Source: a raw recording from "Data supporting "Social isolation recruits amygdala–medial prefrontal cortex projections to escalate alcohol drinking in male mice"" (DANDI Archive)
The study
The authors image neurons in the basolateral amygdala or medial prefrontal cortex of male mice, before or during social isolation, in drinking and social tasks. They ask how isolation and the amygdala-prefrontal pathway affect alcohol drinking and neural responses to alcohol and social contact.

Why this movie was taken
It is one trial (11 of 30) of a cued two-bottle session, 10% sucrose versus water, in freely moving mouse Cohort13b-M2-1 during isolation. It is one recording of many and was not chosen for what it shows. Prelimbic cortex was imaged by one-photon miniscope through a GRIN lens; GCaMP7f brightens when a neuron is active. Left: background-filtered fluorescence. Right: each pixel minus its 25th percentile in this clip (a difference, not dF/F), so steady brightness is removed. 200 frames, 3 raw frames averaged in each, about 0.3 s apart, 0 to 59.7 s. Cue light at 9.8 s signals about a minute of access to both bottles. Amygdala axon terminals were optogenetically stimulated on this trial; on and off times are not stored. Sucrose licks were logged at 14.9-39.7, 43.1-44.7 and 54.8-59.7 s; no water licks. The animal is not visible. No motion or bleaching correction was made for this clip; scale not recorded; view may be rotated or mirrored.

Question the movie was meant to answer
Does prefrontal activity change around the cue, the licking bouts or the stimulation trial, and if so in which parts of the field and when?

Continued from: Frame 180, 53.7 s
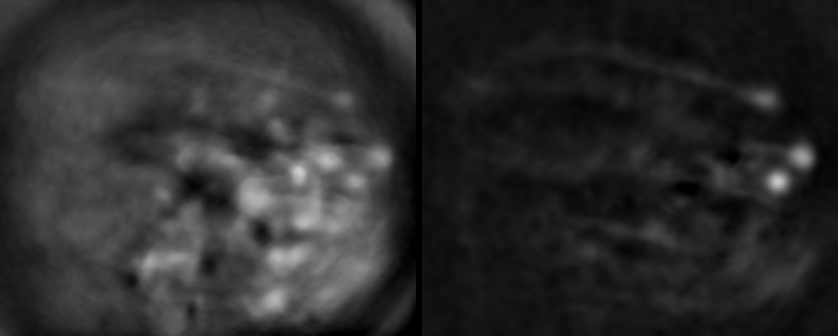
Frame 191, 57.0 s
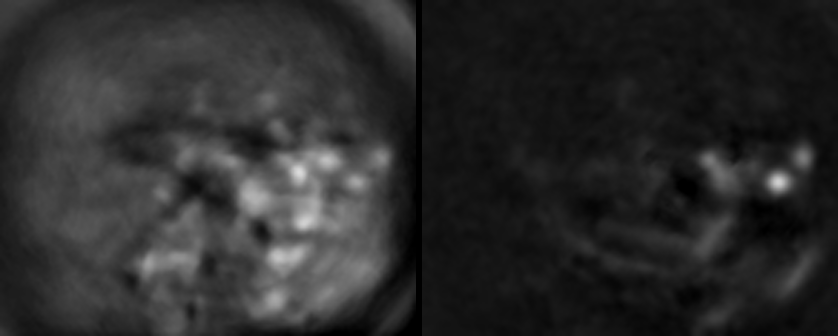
Prelimbic activity reorganises as the mouse resumes drinking at 54.8 s. Cells active just before licking fade while others build. The lens-edge neuron peaks at 54.3 s, alongside a brief response of the neuron nearer the vessel that also fired at 10.2-11.7 and 46.2-47.7 s; both then decline although licking has begun. The outlying soma keeps about half its signal at 54.9 s, when its long process has almost gone, again fitting faster dendritic clearance. The compact soma instead dips, then climbs from 55.2 s to a peak at 56.4 s, so it probably resumes spiking during drinking. An elongated source beside the hollow also builds from 54.9 s and stays lit, perhaps a soma with a proximal dendrite or overlapping cells.

Below, a short oblique streak appears abruptly at 54.6 s, where fluorescence also rises, then fades slowly, as expected of an active cell or thick dendrite. The line it meets spreads into parallel bands, with more streaks along the lens margin. The line is too strong for the small sideways tissue shift, so it is probably dendritic, though a focus change during drinking could contribute. The staggered handover shows no field-wide response to licking or stimulation.

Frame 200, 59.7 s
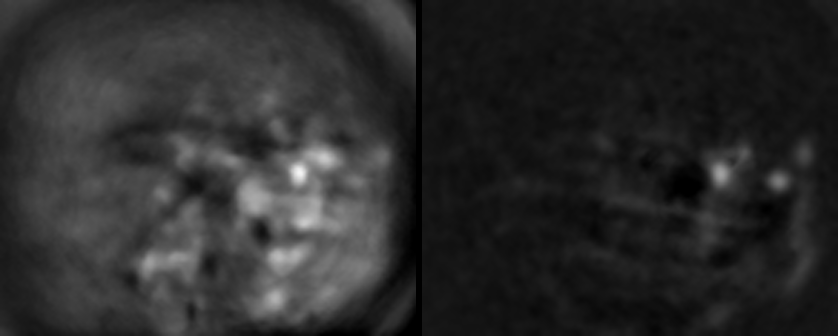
Prelimbic activity concentrates in one neuron as the mouse keeps drinking, about 2 to 5 s into this bout. The elongated source beside the hollow resolves: its far end fades while the other end condenses into a round soma by 58.8 s and brightens through 59.7 s in both views. This favours overlapping cells, one falling quiet as the other spikes repeatedly, though a clearing proximal dendrite could contribute. A short branch toward the vessel joins it from 59.4 s, perhaps a neurite or a neighbour.

The compact soma dims gradually despite continued licking, so its firing probably tapers. The oblique streak fades smoothly over seconds along with the parallel bands, more like calcium clearing from an active cell and its neurites than like tissue displacement. At 59.7 s a thin line crosses the flat half and continues beneath the soma without joining it. It may be another cell's dendrite, but one frame cannot exclude displacement.

Across the minute, small groups take turns around cue and licking; without stimulation times or more trials, their cause remains unresolved.

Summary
Prelimbic neurons admit calcium when they spike, and GCaMP7f reports it, so compact sources that brighten and outlast clearance probably mark repeated firing. Over this minute, small groups took turns. Three strong sources were active at 0 s, well before the cue, and then faded. One cell began firing by 9.6 s, probably just before the cue; others rose at 9.9-11.7 s and, nearly together, at 12.9 s, before licking. One soma came on at lick onset (15.0-15.6 s), but faded as drinking continued. Another fired at about 19.8-21 s. A different neuron led from about 27 s, peaked at 29-31.5 s with a companion, and had lost roughly 40% by 36 s while licking went on. Activity waned further during the lick pause (39.7-43.1 s), re-emerged on the lens-edge side at 43.2-45.9 s, declined by 51 s, and rebounded at 52.5-53.7 s, before the last bout. One soma led at 59.7 s. Thin processes, probably dendrites, intermittently crossed the soma-poor half.

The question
Partly. Activity changes near the cue and licking, mainly in the cell-rich half toward the lens edge, with thin processes reaching the opposite half. Examples are the cells at 10.2-13.5 s, the lick-onset soma at 15.6 s, the decline to 42.9 s, and recruitment at 43.5-45.9 s and 53.7 s. However, turnover also occurs before the cue (0-4.8 s), during continuous licking (19.2-38.7 s) and after a bout (45.9-47.1 s), so no change can be firmly assigned to an event. The best candidate is the lens-edge neuron that fired before two of three bouts. The stimulation effect is not answered: its times are missing. I saw no field-wide synchronous response, but background filtering would hide a uniform one. An unstimulated trial of this mouse, before isolation, shows similar turnover, so stimulation is not needed for it. Sideways tissue movement was small; focus changes remain possible.

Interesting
1. Thin processes lit with somata at 21.0 and 53.7 s, then dimmed first. One forked process lit both times the same neuron fired strongly (10.2 and 46.2 s). These could be apical dendrites carrying back-propagating spikes, with faster calcium clearance in thin branches. I am fairly confident about the dendrites, less about the mechanism. Sparse labelling and two-photon imaging of soma and dendrite together would test this.

2. A lens-edge neuron fired 2.0 and 1.4 s before the first and third bouts, but not before the second, which followed a short pause. The matching site fired about 1 s before the only bout in the unstimulated trial. It could signal approach or lick preparation; confidence is moderate to low with three events. Align this cell to bout starts across all trials, with video and shuffled controls.

3. One neuron stayed bright from about 27 to 39 s, and fell further in the lick pause. It could encode sustained drinking or a motivational state, but it started 11 s into licking and began falling before the pause. In the unstimulated trial the probable same cell rose within about 0.6 s of the first lick and stayed bright over 5 s after the last, so the link to licking is loose. Track it across all 30 trials without display saturation.

4. Dark tissue flanked bright neurons (28.8 s), lightening as the leader dimmed by 42.9 s. Local inhibition is possible, but background filtering is more likely. Reanalyse unfiltered data, then image or silence interneurons.

